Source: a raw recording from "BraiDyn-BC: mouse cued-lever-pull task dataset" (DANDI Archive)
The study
Water-restricted, head-fixed mice learned over 15 sessions to pull a lever with the right forelimb within 1 s of a tone and hold it for water, during wide-field cortical imaging.

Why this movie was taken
It is one of many recordings collected to relate cortex-wide activity to movement and learning; this excerpt was not chosen for its content. Awake male VGluT1-Cre::Ai162 mouse, 122 days old, training day 10. GCaMP6s in excitatory neurons reports population calcium, not single cells, through intact skull. Olfactory bulbs at top, visual cortex at bottom, left hemisphere on the left. Left panel: blue-excited fluorescence, fixed contrast. Right panel: blue minus violet dF/F, brighter = more active, relative to each pixel's 25th percentile in this clip, -3.4% (black) to +17.4% (white); some blood-flow signal may remain on vessels. 199 frames, 0-59.4 s, about 0.3 s each (9 raw frames averaged), so faster events are blurred. Scale not recorded. Tones (0.2 s) at 3.8, 24.7, 55.7 s, each followed by a successful pull; water at 4.2, 25.2, 56.0 s. The lever was also pulled between trials, e.g. 11.3-12.4, 16.8-17.7, 29.2-30.4, 34.4-35.1, 39.9-41.1, 45.3-46.3 s. Licking and body movement were logged.

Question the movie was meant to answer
Does activity across dorsal cortex change around tones, lever pulls, licking and water, where, and when?

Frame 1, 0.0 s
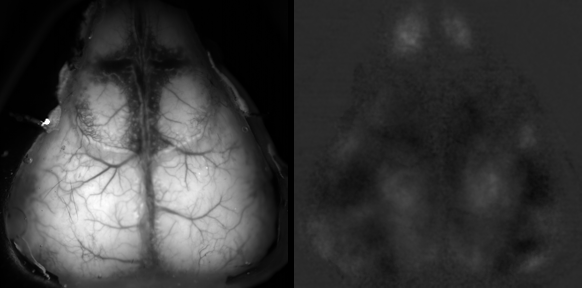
The dorsal cortex of an awake mouse lies under intact skull, with the olfactory bulbs in front, frontal motor areas behind them, then somatosensory and parietal cortex, and visual cortex at the back. Excitatory VGluT1 neurons carry GCaMP6s, which brightens when spiking lets calcium in. Each pixel sums many cell bodies, dendrites and axons, mostly superficial, and the sensor's slow decay outlasts the spikes. Raw fluorescence mainly maps expression, illumination and absorption by blood in the midline sinus and branching vessels, so the dF/F map is the guide to activity.

From other work, a tone-cued pull should engage auditory, motor and forelimb somatosensory circuits, and water should add orofacial activity through licking. By day 10 the mouse has practised this link, and the recording tests where and when these populations respond.

The first tone is still 3.8 s away, and most cortex sits near its low reference level. The bulbs are the most active region, perhaps driven by sniffing or ambient odour. Weaker, roughly mirrored patches in medial somatosensory-parietal cortex suggest that the hemispheres are co-active, probably through callosal or shared thalamic input, while lateral territories dip below reference. This looks like quiet, patterned spontaneous activity, though one frame cannot exclude small movements or residual blood signal.

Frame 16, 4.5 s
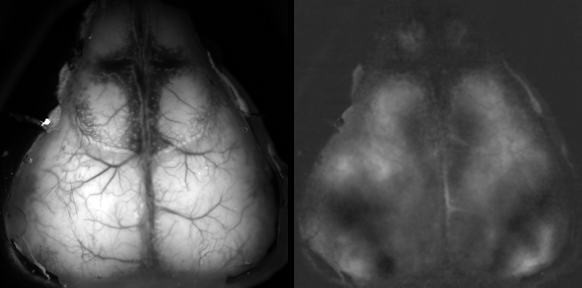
Around the first rewarded trial, the cortex shifts from patchy spontaneous activity to broad activation of frontal and somatosensory areas. Much of somatosensory cortex lies about 3% or more below reference at 1.5-2.4 s and is still low at 3.6-3.9 s, around the tone. It steps up together with both frontal motor fields at 4.2 s, as the lever moves (from 4.1 s) and licking begins (4.3 s), so movement probably drives most of the onset. By 4.5 s the left hemisphere has the more distinct somatosensory foci, plausibly including the forelimb area opposite the pulling limb. Reaching, touch, licking and arousal probably all contribute, and their slow calcium signals overlap. The midline sinus and its veins flash at 4.2 s. Blood in them absorbs light, so brightening suggests that they briefly hold less of it; in running mice, large draining veins lose blood early at movement onset (PMC11931294).

Before the tone, body load is low and no lick or pull is logged, yet cortex is active. Visual and retrosplenial cortex surge bilaterally at 0.6 s and subside by 1.2 s; visual foci return at 2.1 s and climb again by 3.9 s, while frontal fields brighten at 2.4-3.0 s and fade. These are probably spontaneous events, though small facial movements cannot be excluded. The visual patches predate the tone, so they are not clearly tone-evoked.

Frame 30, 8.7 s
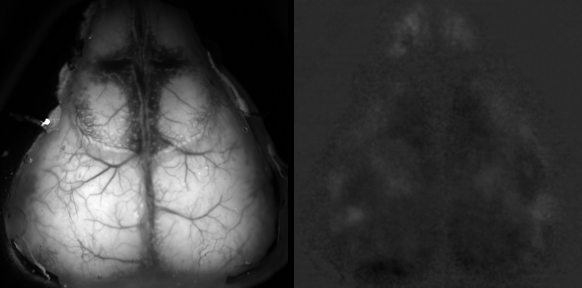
The sensorimotor response holds a plateau through the first pull and its licking, then steps higher and shuts down. From 4.5 to 5.7 s frontal and somatosensory cortex change slowly; at 6.0-6.3 s the left forelimb focus jumps from about 11% to 16% and lateral frontal cortex from about 7% to 12%. The step coincides with another lick (5.9-6.1 s) and a second pull (6.2-6.5 s), so renewed movement explains this late peak better than a lingering response to tone or water. Mouth and paw drive cannot be separated here.

Frontal motor cortex peaks near 6.0-6.3 s and is fading by 7.2 s, while somatosensory cortex, including probable limb and trunk areas, stays high, helped perhaps by a brief third pull at 7.0 s. This may mean that sensory feedback outlasts motor drive. Both hemispheres join in, but the left stays stronger, which fits right forelimb use. Medial frontal cortex remains weaker throughout.

Between 7.2 and 8.1 s most of the response collapses, briefly leaving posterolateral patches, possibly posterior barrel or neighbouring association cortex. The olfactory bulbs stay bright at 8.1 s, so they are not simply following cortex; sniffing may drive them. By 8.7 s the cortex is near baseline.

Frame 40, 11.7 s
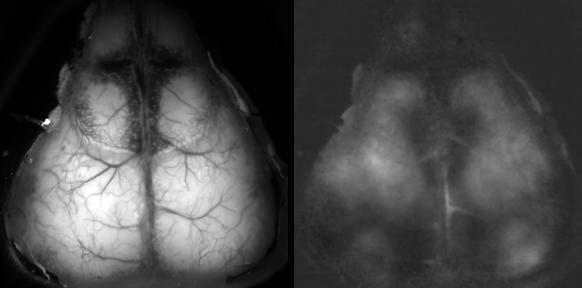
A lever pull with no tone or water recruits much the same frontal and sensorimotor network as the rewarded trial, so neither cue nor reward is needed for this activation. The mouse also licks from 11.4 to 12.0 s, so paw and mouth drive are again combined, and an expectation of water may be present. Cortex is largely quiet through 10.8 s; by 11.7 s, early in the 11.3-12.4 s pull, both frontal motor fields and somatosensory cortex are bright, while medial frontal cortex stays low. The strongest focus lies in left somatosensory cortex, plausibly the forelimb area receiving touch and proprioception from the right paw. The broad bilateral response suggests licking, posture or arousal also contributes.

At 11.1 s, the midline sinus and its tributary veins brighten before most cortex does. Activity-driven blood flow would add absorbing blood and come later, so this probably reflects blood leaving the large veins as the body starts to move, as in running mice (PMC11931294); the slow sensor also delays the cortical signal.

Visual cortex follows its own course: posterolateral patches, stronger on the right, appear by 9.9-10.2 s, weaken, then brighten again at 11.7 s. The bulbs dip at 9.3-9.9 s, again independently of sensorimotor cortex.

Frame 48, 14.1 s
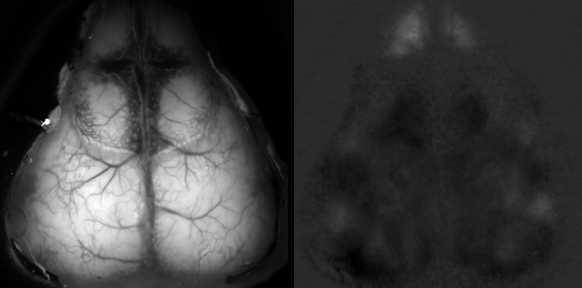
The sensorimotor network switches off in stages as the unrewarded pull ends. Frontal motor fields and somatosensory cortex stay active at 12.0 s. After the lever returns at 12.4 s, frontal cortex fades first, while left somatosensory cortex keeps its focus through 12.9 s. Most of the remaining response then drops between 13.2 and 13.8 s, probably because excitatory drive is withdrawn as the limb settles, with sensor decay smoothing the fall. The rewarded trial ended in the same order, so that sequence does not depend on water.

Posterolateral patches, possibly posterior barrel or neighbouring auditory-association cortex, strengthen at 12.9-13.2 s and outlast the rest, just as the olfactory bulbs brighten. Rodents often couple whisking to sniffing, so a shared bout could explain both, but neither behaviour is visible. The bulbs stay active at 14.1 s, while medial frontal-motor cortex and, more deeply, left visual cortex fall below reference, through reduced firing or residual blood signal.

The sinus loses its brightness by 12.6 s, as expected if the large veins refill once movement is under way.

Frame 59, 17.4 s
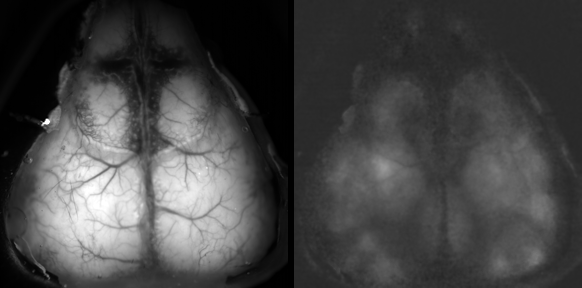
A second uncued pull recruits the sensorimotor network again, from an unusually low starting point. After the bulbs dim at 14.7 s, visual cortex develops paired posterior foci by 15.3 s that persist through 16.2 s, while medial somatosensory-parietal cortex, probably including hindlimb and trunk areas, sinks below reference, most deeply on the right. Body load is low at 14-16 s (0.2 of the session average), so reduced body input while the mouse is still, with visual cortex spontaneously active, is a plausible reason; residual blood signal could deepen the dip.

From 16.5 s, just before the pull is logged at 16.8 s, lateral and medial somatosensory areas begin rising together on both sides. The lateral areas pass reference first because they start from a shallower dip. A lick at 16.9 s suggests that mouth movement contributes. By 17.4 s frontal fields and most somatosensory cortex are active, and the compact left focus, plausibly forelimb cortex, returns, making its link to right-paw pulls more convincing.

The sinus and its veins flash at 16.8 s but are dark by 17.4 s as cortex brightens. This repeated mismatch fits brief venous emptying at movement onset rather than neural activity.

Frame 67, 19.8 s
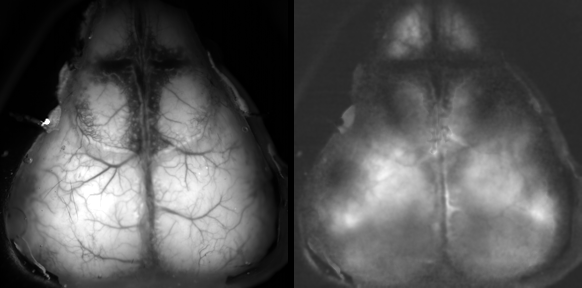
The pull ends, but the sensorimotor network does not simply switch off. It reorganises, then surges again as the mouse makes two brief pulls (19.2-19.4 and 19.8-20.1 s) without a logged lick. After the lever returns at 17.7 s, frontal cortex fades by 18.6 s, while medial somatosensory cortex, probably hindlimb and trunk, stays active in a band reaching the posterolateral patches. Those patches strengthen by 18.3 s as the bulbs brighten, repeating the pairing seen after the previous pull.

By 19.5 s both somatosensory cortices climb again, brightest on the left, near 13%. Medial frontal cortex (about 4%) now exceeds lateral frontal cortex (about 1%), the reverse of the earlier pulls, and a left lateral somatosensory patch, perhaps face cortex, stays low. Since the earlier pulls came with licking, lateral frontal and lateral somatosensory activity may belong more to the mouth than to the lever. Body load is twice the session average, so postural or hindlimb movement with arousal probably drives the medial pattern. Visual cortex, below reference on the left at 18.9 s, rises with it.

The sinus and veins flash at 19.8 s, as the second brief pull begins, again fitting venous emptying with movement.

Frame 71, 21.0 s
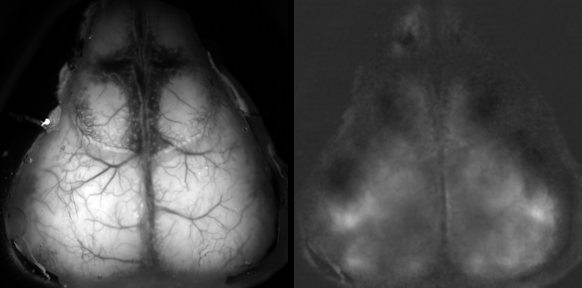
The surge with the two brief pulls now dies away, returning the cortex towards the pattern that followed the earlier pull. Medial somatosensory cortex is still bright on both sides as the second pull ends at 20.1 s, then fades steadily to 21.0 s. This probably reflects loss of excitatory drive, smoothed by sensor decay. Lateral frontal cortex and the left lateral somatosensory patch, perhaps face cortex, stay low, so activity withdraws towards the back rather than ending everywhere together.

The posterolateral patches outlast it again. Visual cortex, which rose during the surge, peaks slightly later, near 20.4 s, and holds up better, with a left focus becoming clearer by 21.0 s. Visual and body-related activity can thus rise together, but they fall at different speeds.

Both bulbs fade markedly while the patches persist. That weakens the shared whisking-sniffing explanation, unless slow decay prolongs the patches.

The tributary veins lose their brightness by 20.1 s, but the sinus stays bright beside dark flanks through 20.4 s and fades by 21.0 s. Large veins probably refill as the movement subsides.

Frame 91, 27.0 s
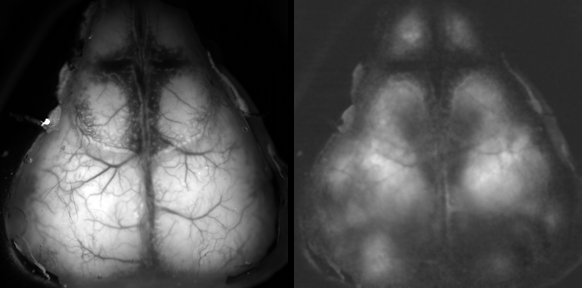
The second rewarded trial reactivates the sensorimotor network from a nearly silent cortex. The posterior activity first rallies briefly, with medial somatosensory cortex brighter again at 21.9 s. By 23.1-24.0 s most cortex is at or below reference. Left visual cortex then rises to about 6% at 24.3 s, before the tone, so that activity is spontaneous or visual rather than cued.

At 24.9 s, just after the tone, cortex has risen only diffusely, while the sinus and its veins flash. That order again favours venous emptying as the pull begins over activity-driven blood flow.

Frontal and somatosensory cortex peak at 25.5 s, within the first pull (25.1-26.1 s) and licking (25.3-25.8 s), with the left forelimb focus near 14%. They sag by 26.4 s, then partly recover by 27.0 s with a second pull (26.5-27.0 s), as the bulbs brighten. Medial frontal cortex stays low. The late rise therefore follows renewed pulling rather than simple growth after reward. The right hemisphere is below the left at the first peak but matches it at the second, suggesting bilateral posture or mouth input beyond right-paw feedback.

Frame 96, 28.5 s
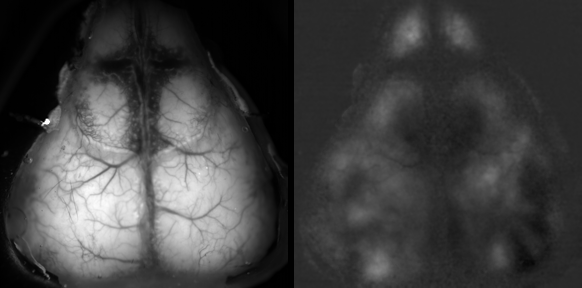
The sensorimotor network disengages after the second reward. Frontal and somatosensory cortex hold through 27.3 s, just after the second pull ends at 27.0 s, then fade smoothly on both sides to 28.5 s, much as in the first trial. The sinus dims by 27.6 s as sensory and motor drive falls, with sensor decay smoothing the decline. Unlike earlier shutdowns, frontal cortex does not clearly fade first: its lateral strips outlast much of medial somatosensory cortex, perhaps through mouth movement that the lick sensor does not register. Medial frontal cortex sinks to about reference, while a compact right somatosensory focus and the left posterolateral patch remain.

Left visual cortex stays active and a small right counterpart emerges. Beside it, right posterolateral cortex darkens from 27.3 s and shows branching streaks by 28.5 s. That vascular pattern suggests residual blood absorption, though reduced firing may contribute.

Both bulbs brighten slightly to 27.9-28.2 s, so they again outlast sensorimotor cortex.

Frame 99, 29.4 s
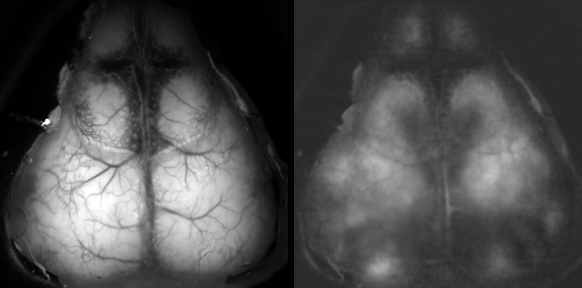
The sensorimotor network re-engages with a third uncued pull, and it starts before the lever is logged as moving at 29.2 s. Frontal and somatosensory cortex rise diffusely at 28.8 s, as licking begins (28.9-29.2 s) and the sinus and its tributary veins brighten, so mouth movement probably accounts for much of the early rise. By 29.4 s the vascular flash is weakening while somatosensory cortex keeps climbing, as expected if excitatory drive, probably including touch and proprioception, is growing.

Medial frontal cortex recovers but remains a low pocket, as in earlier pulls accompanied by licking. Right somatosensory cortex now equals or exceeds the left, building around the focus left from the reward period. The left forelimb bias is therefore less consistent than I suggested, and bilateral mouth or postural input may weigh more here.

Left visual cortex stays active throughout, so it need not oppose body-related activity. The bulbs hold until 29.1 s, then dim sharply as cortex rises. The dark, streaked right posterolateral region also recovers.

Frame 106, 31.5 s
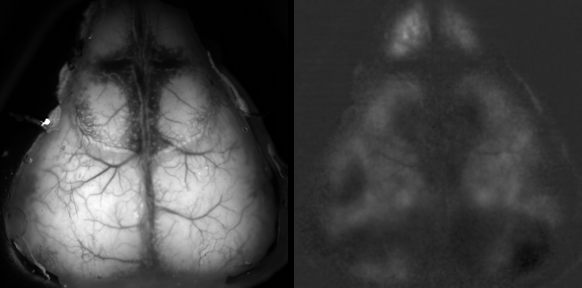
The sensorimotor network sustains its response through the pull, then disengages after the lever returns at 30.4 s. The two somatosensory cortices are nearly equal by 30.3 s, while frontal cortex is already weakening. Both sides then fade steadily to 31.5 s, leaving faint lateral frontal strips and small paired medial-posterior foci, perhaps trunk cortex. Movement-related input is probably ending, with sensor decay smoothing the fall. The sinus dims by 30.0 s while cortex is still bright, so the sustained phase is not simply the vascular change that accompanies movement onset.

The posterolateral bands, possibly posterior barrel or neighbouring auditory-association cortex, sharpen at 30.6 s just as the bulbs brighten, as after the two earlier uncued pulls. This revives the whisking-sniffing idea, although the bands then fade while the bulbs stay bright.

The left visual focus weakens through 30.3-30.6 s, before somatosensory cortex falls, then spreads and rebounds briefly at 30.9-31.2 s as body-related activity declines. The rebound is small, about 2%, so it gives little support to a fixed opposition between the two. A left lateral somatosensory patch and right posterolateral cortex go dark, through reduced firing or residual blood absorption.

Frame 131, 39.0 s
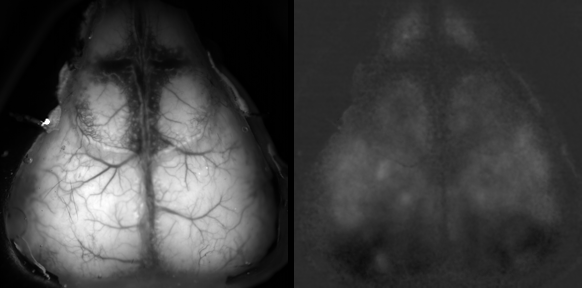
The sensorimotor network goes quiet, responds to a fourth uncued pull, falls quiet again, then starts to rise before the next pull. By 32.7 s cortex and bulbs are near or below reference. Visual cortex then develops paired foci by 33.9 s, stronger on the left.

The pull (34.4-35.1 s), with licking at 34.5-34.7 s, opens with a flash of the sinus and veins at 34.2-34.5 s. At 35.4 s, just after it, a compact left somatosensory focus near 11% dominates a broad bilateral response. The right has no equal, which restores the case for forelimb cortex receiving right-paw touch and proprioception. Medial frontal cortex stays low. By 36.6 s a weaker left focus remains, while the bulbs outlast most of cortex.

At 37.8 s much of cortex lies below reference, during low body load, through reduced firing, perhaps deepened by residual blood absorption. The sinus and its veins then flash at 38.4-38.7 s and lateral somatosensory cortex is active by 39.0 s, with small left foci, 0.9 s before the lever moves. The flash resembles those at pull onsets, so the mouse is probably already moving or bracing, though no lick or pull is logged yet.

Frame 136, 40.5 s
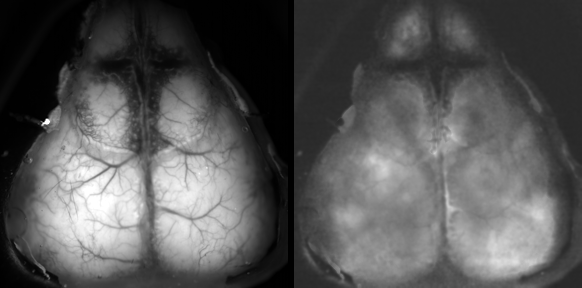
The sensorimotor network builds gradually towards the fifth uncued pull, then nearly all dorsal cortex joins in one step. From 39.3 to 39.9 s, before and as the lever starts moving, both lateral somatosensory cortices are active. A right anterolateral focus, probably face or forelimb cortex, leads; because it lies on the side of the pulling limb and a lick is logged at 39.8 s, mouth movement, whisking or left-paw posture seems likelier than right-paw feedback. By 40.2 s it fades while the compact left focus emerges, as expected if touch and proprioception from the right paw now arrive. The posterolateral bands sharpen during the pull, so they are not only an after-pull feature.

At 40.5 s visual cortex, until then low, jumps on both sides, most strongly on the right, with retrosplenial cortex. Medial frontal cortex rises in the same step to about 5%, matching or exceeding lateral frontal cortex, as in the 19.2-20.1 s surge. Body load reaches 2.3 times the session average over 40-42 s, so vigorous whole-body movement with arousal probably recruits this wider pattern; visual input or spontaneous drive could add to it. The sinus brightens too, so altered blood absorption may inflate the step, but hardly explains the right-sided visual peak. The bulbs dip at 40.2 s before recovering.

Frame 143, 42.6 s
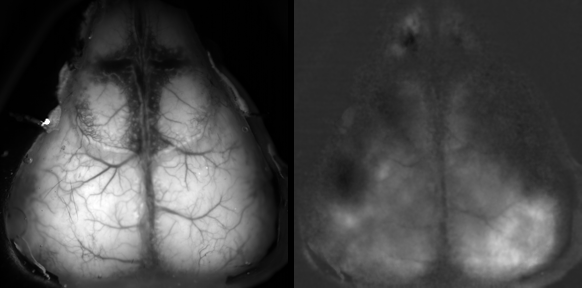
Visual cortex becomes the dominant active territory as the sensorimotor network disengages, strongly on the right. Its activity spreads and strengthens until about 41.4 s, when another brief pull follows the lever's return at 41.1 s, then declines slowly. Left visual cortex follows nearly the same rise and fall but reaches only about 10%, while the right reaches the top of the display range, above 17%. This shared timing, during the heaviest body movement so far, suggests a common drive such as arousal with movement; the right-sided excess suggests added input, perhaps from the left visual field or eye, or a spontaneous bias. The sinus is much dimmer by 42.0 s while the right territory is still bright, so its activity is unlikely to be mainly vascular. By 42.6 s a brighter rim surrounds a dimmer centre, possibly higher visual areas outlasting part of primary visual cortex.

Lateral frontal cortex fades by 41.4 s, before medial somatosensory cortex, again fitting motor drive ending ahead of body feedback. A small left somatosensory focus, plausibly forelimb cortex, and the left posterolateral patch remain. Between them and the lateral edge, the left lateral somatosensory patch darkens progressively from 41.1 s, through reduced firing or residual blood absorption. The bulbs fade too, so they do not outlast cortex this time.

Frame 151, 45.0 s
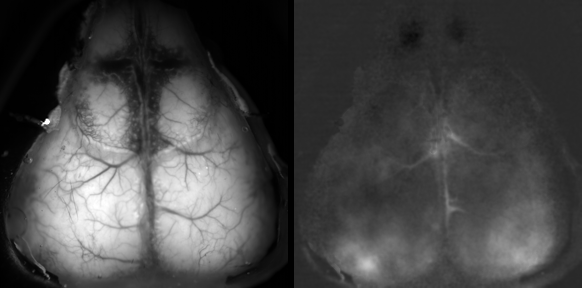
Visual cortex stays active while the sensorimotor network falls quiet, and its balance shifts between hemispheres. The large right territory has fallen only partly by 43.2 s. At 43.5-43.8 s both sides then strengthen together: a compact left focus, in probable primary visual cortex, grows while part of the right territory rebounds slightly. The right drops again from 44.1 s, and the left focus becomes the brightest spot by 44.7 s. The joint step suggests a shared input, such as a visual or spontaneous event, with different weights or decay on each side; it does not require separate local drives.

Medial somatosensory cortex loses most of its activity by 43.5 s, and the bulbs drop below reference, perhaps as sniffing slackens. Body load over 42-44 s is low, so this visual activity needs no vigorous movement. Right lateral somatosensory cortex, probably including face areas, dips most at 42.9-43.5 s, then recovers by 44.7 s, through returning activity or clearing blood absorption.

At 45.0 s, as licking is about to start (45.2 s) and just before the next logged pull, the sinus and its veins flash abruptly while cortex rises only diffusely. Movement onset probably empties these veins again, so part of that early rise may be reduced absorption.

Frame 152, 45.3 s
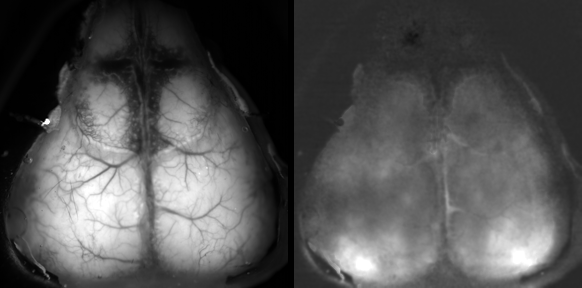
Both visual cortices surge together as the sixth uncued pull begins, with licking already under way (45.2-45.9 s), while the sensorimotor network is only starting to engage. The left visual focus intensifies and the right territory gains a compact focus of its own, nearly its mirror image. This joint step points to a shared input, such as arousal with movement onset, a common visual input or callosally coordinated spontaneous activity, acting on cortex that was already partly active.

Frontal and somatosensory cortex brighten more modestly on both sides. Left anterior somatosensory cortex leads slightly, but the compact focus I have attributed to forelimb cortex is not yet distinct, plausibly because paw feedback has only begun. Left parietal cortex stays relatively low.

The tributary veins are already weakening as cortex rises, although the posterior sinus stays bright. As in the third uncued pull, that order favours venous emptying at movement onset before growing neural drive. Reduced absorption may still inflate the diffuse rise, but it hardly explains the paired visual foci. The right bulb recovers to reference while the left stays slightly below.

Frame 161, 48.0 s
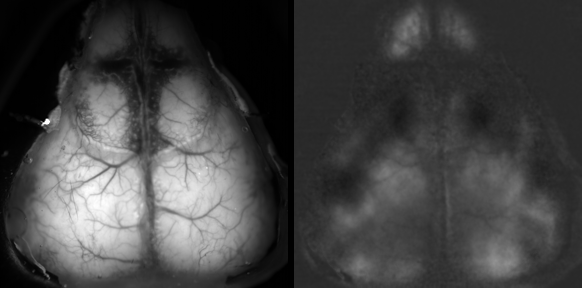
The sensorimotor network responds to the pull, then hands activity from lateral to medial body areas as the lever returns. Right visual cortex peaks near 45.6 s and fades. The left reaches the top of the display range at 45.6 s and is slower to fall. At 46.2 s two left somatosensory foci stand out. The more medial is plausibly forelimb cortex receiving right-paw feedback, the lateral one perhaps face cortex, in keeping with licking until 45.9 s.

By 46.8 s, after the lever returns at 46.3 s, medial somatosensory cortex, probably hindlimb and trunk, has brightened, mainly on the left, and joins the posterolateral bands. The bulbs switch on over 46.2-46.8 s, from below reference. This repeats the state after the second pull, and body load is again about twice the session average, which supports a change in posture; whisking and sniffing remain guesses.

The sinus brightens again from 46.5 s and stays bright to 47.4 s, around another brief pull (47.1-47.3 s) without a logged lick, when lateral frontal cortex keeps falling. By 48.0 s somatosensory activity is fading, while medial frontal and left lateral somatosensory cortex fall to reference or slightly below, through reduced firing or residual blood absorption. Both visual cortices keep foci, and the bulbs stay active.

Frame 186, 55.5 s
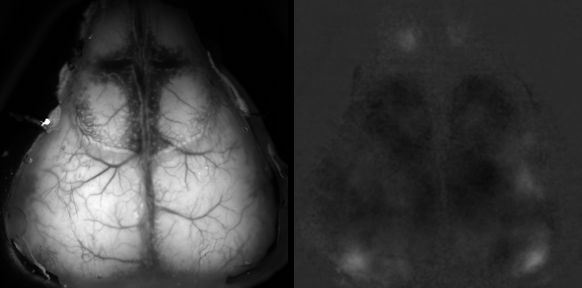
The sensorimotor network completes one more pull cycle, then falls silent before the third tone. After near-quiet at 49.2 s, the sinus and veins flash at 50.4 s as frontal and lateral somatosensory cortex rise. The lever is pulled at 50.6-51.1 s with a lick at 50.7-50.9 s, and somatosensory cortex peaks at 51.0-51.3 s, strongest at left foci that plausibly include forelimb cortex. By 51.6 s the vessels are dark and the response is already falling. This matches the earlier uncued pulls: venous emptying at onset, then paw, mouth and body drive.

By 53.1 s most cortex is at or below reference, but paired posterolateral visual foci remain. They strengthen by 54.3 s, with fainter medial frontal and retrosplenial bands, while the bulbs dip. Body load is low (0.3 of the session average at 52-56 s) and no lick or pull is logged, so this activity is probably spontaneous or visual drive during bodily quiet.

At 55.5 s, essentially pre-tone, the visual foci are smaller, a weak right lateral somatosensory patch persists and frontal cortex is low, so no clear preparatory motor rise precedes the cue.

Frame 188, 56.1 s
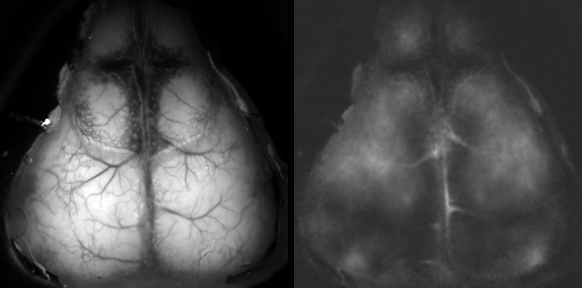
The third tone and pull switch the sensorimotor network on within about half a second, from a quiet, partly below-reference start. At 55.8 s, just after the tone and as the lever begins to move (55.9 s), lateral somatosensory cortex rises modestly on both sides, still led by the right patch that predates the cue, while the sinus and its veins flash. By 56.1 s both frontal motor fields and somatosensory cortex are broadly active, and the left focus, plausibly forelimb cortex receiving right-paw feedback, is now the brightest cortical site. Water has only just arrived and licking is logged from 56.2 s, so most of this rise probably reflects the pull, the approach to licking, posture and arousal rather than drinking.

Medial frontal and medial parietal cortex stay low, as in earlier pulls with licking. The vascular flash persists, so venous emptying may inflate the diffuse step, but hardly explains its regional pattern.

The paired visual foci barely change, showing that they are not tone-evoked and can coexist with movement-related activity. Only a faint new patch appears at the left posterolateral margin, near the expected auditory cortex, and averaging could blur a briefer response.

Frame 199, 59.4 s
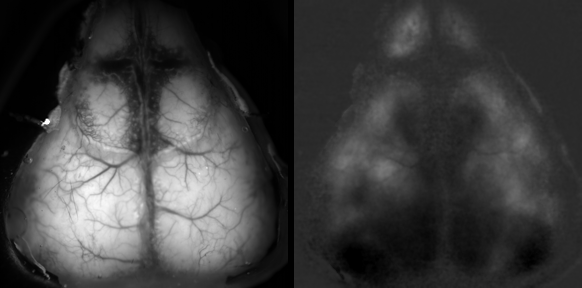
The sensorimotor network builds in two stages after the third cue, while visual cortex switches from active to deeply suppressed. The compact left focus, plausibly forelimb cortex, reaches about 12% at 56.4 s and holds through 57.3 s, during the pull (to 57.4 s) and licking (to 57.0 s), even after the sinus goes dark, so this plateau is not mainly vascular. At 56.4-57.0 s patches also appear at both posterolateral margins, clearest on the left. They lie near the expected auditory cortex and could answer the tone, the water-valve sound or reward.

A second step begins at 57.9 s and peaks at 58.2 s, when a more lateral left focus, perhaps face cortex, joins strongly and frontal fields brighten. Another pull is logged at 58.3 s, so renewed movement explains it better than a slow response to water, as in the earlier trials. Activity then fades, leaving lateral frontal and somatosensory strips at 59.4 s.

The left visual focus weakens by 56.7 s and the right more slowly, gone by about 57.6 s. By 58.8-59.4 s the darkest spots occupy nearly the same sites. Reduced firing after that activity or delayed blood absorption could explain this. The bulbs are dim at 56.4-57.0 s, then brighten from 57.3 s while sensorimotor cortex is still climbing, perhaps through renewed sniffing.

